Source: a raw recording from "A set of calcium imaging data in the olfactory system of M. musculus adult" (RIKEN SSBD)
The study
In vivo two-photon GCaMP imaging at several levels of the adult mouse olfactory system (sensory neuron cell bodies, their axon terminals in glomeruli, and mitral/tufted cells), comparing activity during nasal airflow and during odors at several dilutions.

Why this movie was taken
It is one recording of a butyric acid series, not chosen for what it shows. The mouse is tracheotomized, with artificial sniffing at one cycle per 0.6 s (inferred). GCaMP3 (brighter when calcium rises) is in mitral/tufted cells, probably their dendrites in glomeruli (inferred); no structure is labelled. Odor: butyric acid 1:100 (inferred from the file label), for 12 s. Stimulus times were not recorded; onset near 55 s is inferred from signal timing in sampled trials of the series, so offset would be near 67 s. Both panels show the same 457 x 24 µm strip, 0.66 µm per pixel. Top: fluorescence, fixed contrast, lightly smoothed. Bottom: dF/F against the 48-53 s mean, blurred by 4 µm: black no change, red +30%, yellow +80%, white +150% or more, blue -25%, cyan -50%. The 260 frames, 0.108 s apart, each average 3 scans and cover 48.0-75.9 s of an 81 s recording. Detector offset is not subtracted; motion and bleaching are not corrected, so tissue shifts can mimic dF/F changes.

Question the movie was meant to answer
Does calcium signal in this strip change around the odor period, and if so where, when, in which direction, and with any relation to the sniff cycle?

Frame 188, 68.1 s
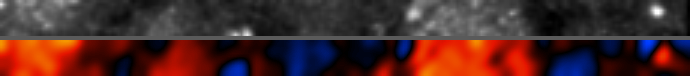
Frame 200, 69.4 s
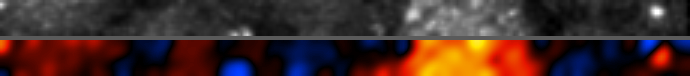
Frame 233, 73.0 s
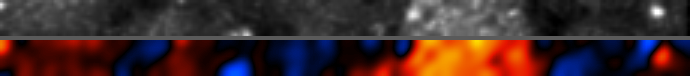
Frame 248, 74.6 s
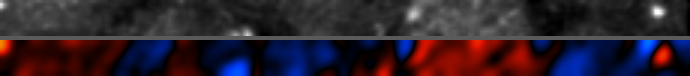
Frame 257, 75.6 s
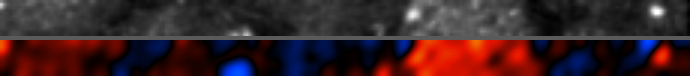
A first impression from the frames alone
Output neurons fire larger sniff-locked volleys after odor than during sustained odor. Seen: volleys of about 16% in sustained odor jump to about 40% at 68.1-68.2 s, grow to about 55% by 70.6 s and wane to about 37% at 75.4 s, filling the glomerulus with a sharp border. This is over five times its pre-odor airflow rhythm and lasts at least 8 s after inferred offset. Notes report the same in repeat trials without the tissue jerk. Inference: it is neither a simple return to airflow drive nor a short rebound. Whether it is residual odor, lifted inhibition or changed sensory gain is open.

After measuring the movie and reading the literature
One smell unit fires harder after odor ends
In one glomerulus of one mouse's olfactory bulb, the calcium pulse with each sniff at least about doubled within about a second of the apparent end of a strong butyric acid stimulus and stayed large for the roughly 8 seconds still filmed, in four of four trials, with pulses timed nearly as during odor rather than as in clean air.

What could not be tested comes first: there is no odor-concentration trace, blank, dilution series, drug or sensory-terminal recording, and all four trials show the same glomerulus. The cause is therefore inferred.

What is seen repeats in 4 of 4 trials. In the glomerulus between the mid-strip bright spot and the dark gap, butyric acid evokes a large onset response (42-66% dF/F) that collapses within about two seconds to small sniff-locked pulses while odor continues. When odor apparently ends, the pulses grow to 2.0-2.5 times their sustained-odor amplitude and 3.9-5.4 times the pre-odor airflow rhythm. They wane slowly and persist when the clip ends at 75.9 s. The switch comes at about 68 s, within roughly a second of the last strong right-hand signal (67.2-67.3 s).

It is not motion. Movie 19 jerks at 67.5 s, but rigid correction barely changes the amplitudes, two trials have no lasting shift at offset, and only one sharply bordered glomerulus is enhanced. Averaging three scans per frame affects all periods alike. It is not a general rise in airflow sensitivity: the right-hand airflow rhythm falls to about 0.7 of its earlier size and that of columns 100-120 to below a quarter.

Timing within the sniff adds a test. On motion-corrected gray data, this glomerulus leads the right-hand one by 21-39 degrees in air, 89-95 in odor and 84-95 after offset. All 44 of 44 post-offset cycles lie nearer its odor phase than its air phase. The match is not exact: pulses are 9-15 degrees later than in odor in 4/4. The simplest inference is residual odor driving sensitive receptors more effectively than the full stimulus did. Stronger drive of any kind could also advance phase.

Conway et al. 2024 (PMC11633753) is the nearest known result: the most sensitive glomerulus fails rapidly at strong concentration and rebounds afterwards. They found the failure in sensory terminals, unaffected by presynaptic blockers, and modelled it as depolarizing block. That is my leading explanation. Against it here: the signal never falls below baseline during odor, and neighbours except a weak far-left signal show no residual odor response. Lifted lateral inhibition, as modelled for non-monotonic glomeruli (PMC11908152), remains open.

The source record has no paper text and the paper was not found. This is a well-repeated new case of a known kind. Left as new, relative to the passages read, is that the rebound is sniff-locked near odor phase. 'Output neurons fire' is inference: calcium was imaged, probably in dendrites. A dilution series with terminal imaging and a nostril concentration trace would decide.

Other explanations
1. Lateral or feed-forward inhibition from strongly driven neighbours is lifted at offset while weak residual odor drives G (about 27%). For: timing matches the fall of the right-hand glomerulus; non-monotonic mitral/tufted glomeruli are common and modelled by interglomerular inhibition (PMC11908152). Against: that preprint says its decrease is not rapid adaptation, whereas G has a big onset then collapses. Duration does not exclude it, because residual odor could outlast the inhibition.
2. Long-lasting afterdischarge, or raised airflow sensitivity, in G's sensory neurons without residual odor (about 10%). For: only G is enhanced. Against: phase is near odor phase in 44/44 cycles. Stronger drive alone could advance phase, but the smaller odor-period volleys have an equally early, slightly earlier, phase. Weakened, not excluded.
3. General increase in airflow gain (<2%). Against: right-hand airflow rhythm 0.66-0.76x; columns 100-120 rhythm falls to about 0.12-0.24x in 4/4.
4. Motion, focus, bleaching or display artefact (<1%). Against: 4/4 trials, motion correction, sharp border, neighbours change oppositely.
5. Odor still at full strength after 67 s (<2%). Against: right and second-left glomeruli are near baseline by about 69 s.

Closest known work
Nearest: PMC11633753 (Conway et al. 2024, opened): same - most sensitive glomerulus rapidly adapts to strong odor and rebounds after it ends, in mitral/tufted dendrites and somas; same rapid adaptation in sensory terminals; Fig. 2H and 2K captions describe the rebound and its concentration-dependent delay. Differs - ethyl tiglate, drop below baseline; the passages read give no sniff-cycle phase of the rebound. Left as new: the rebound here is sniff-locked near odor phase, for butyric acid, in one glomerulus.
PMC11908152 (Subramanian et al. 2025 preprint, opened): same - non-monotonic mitral/tufted glomeruli, linked to sensitivity; differs - response during odor, explained by bulb inhibition; no rebound passage found.
PMC3578271 (opened): OFF responses of juxtaglomerular neurons, described as transient, not a whole glomerulus's sniff-locked volleys.
PMC6397952 (opened): some mitral/tufted cells signal concentration decrements sniff by sniff; spikes, not an 8 s glomerular rebound.
PMC4672005 (opened): adaptation and concentration share effects on mitral/tufted responses; no post-odor passage found.
PMC4585128 (abstract only): habituation reflects reduced peripheral input.

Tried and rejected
Motion as cause: corrected movie 19 and used trials without a jerk at offset; effect unchanged. Phase as a product of colour decoding, the 4 µm blur or neighbour bleed: repeated on motion-corrected gray data in 6-column bins; in the bins inside G the air phase is consistently later than odor and post phase, in 4/4 trials. General gain rise and return to airflow drive: rejected. Exactly identical phase in odor and after: rejected, 9-15 deg later in 4/4. Onset order as proof of high sensitivity: kept as weak only. Gray-scale percentages (up to about 100% in G) not used because display scaling removes an unknown offset. Another trial number was not available; one further literature query was refused at the search limit.
Excerpting and averaging: each frame averages 3 scans (0.108 s, about 5.6 frames per sniff), which blunts peaks equally in all periods and cannot create a period-specific rise or phase change. The clip ends at 75.9 of 81 s, so the end of the effect is unseen. A single optical plane could mix dendrites of several cells.

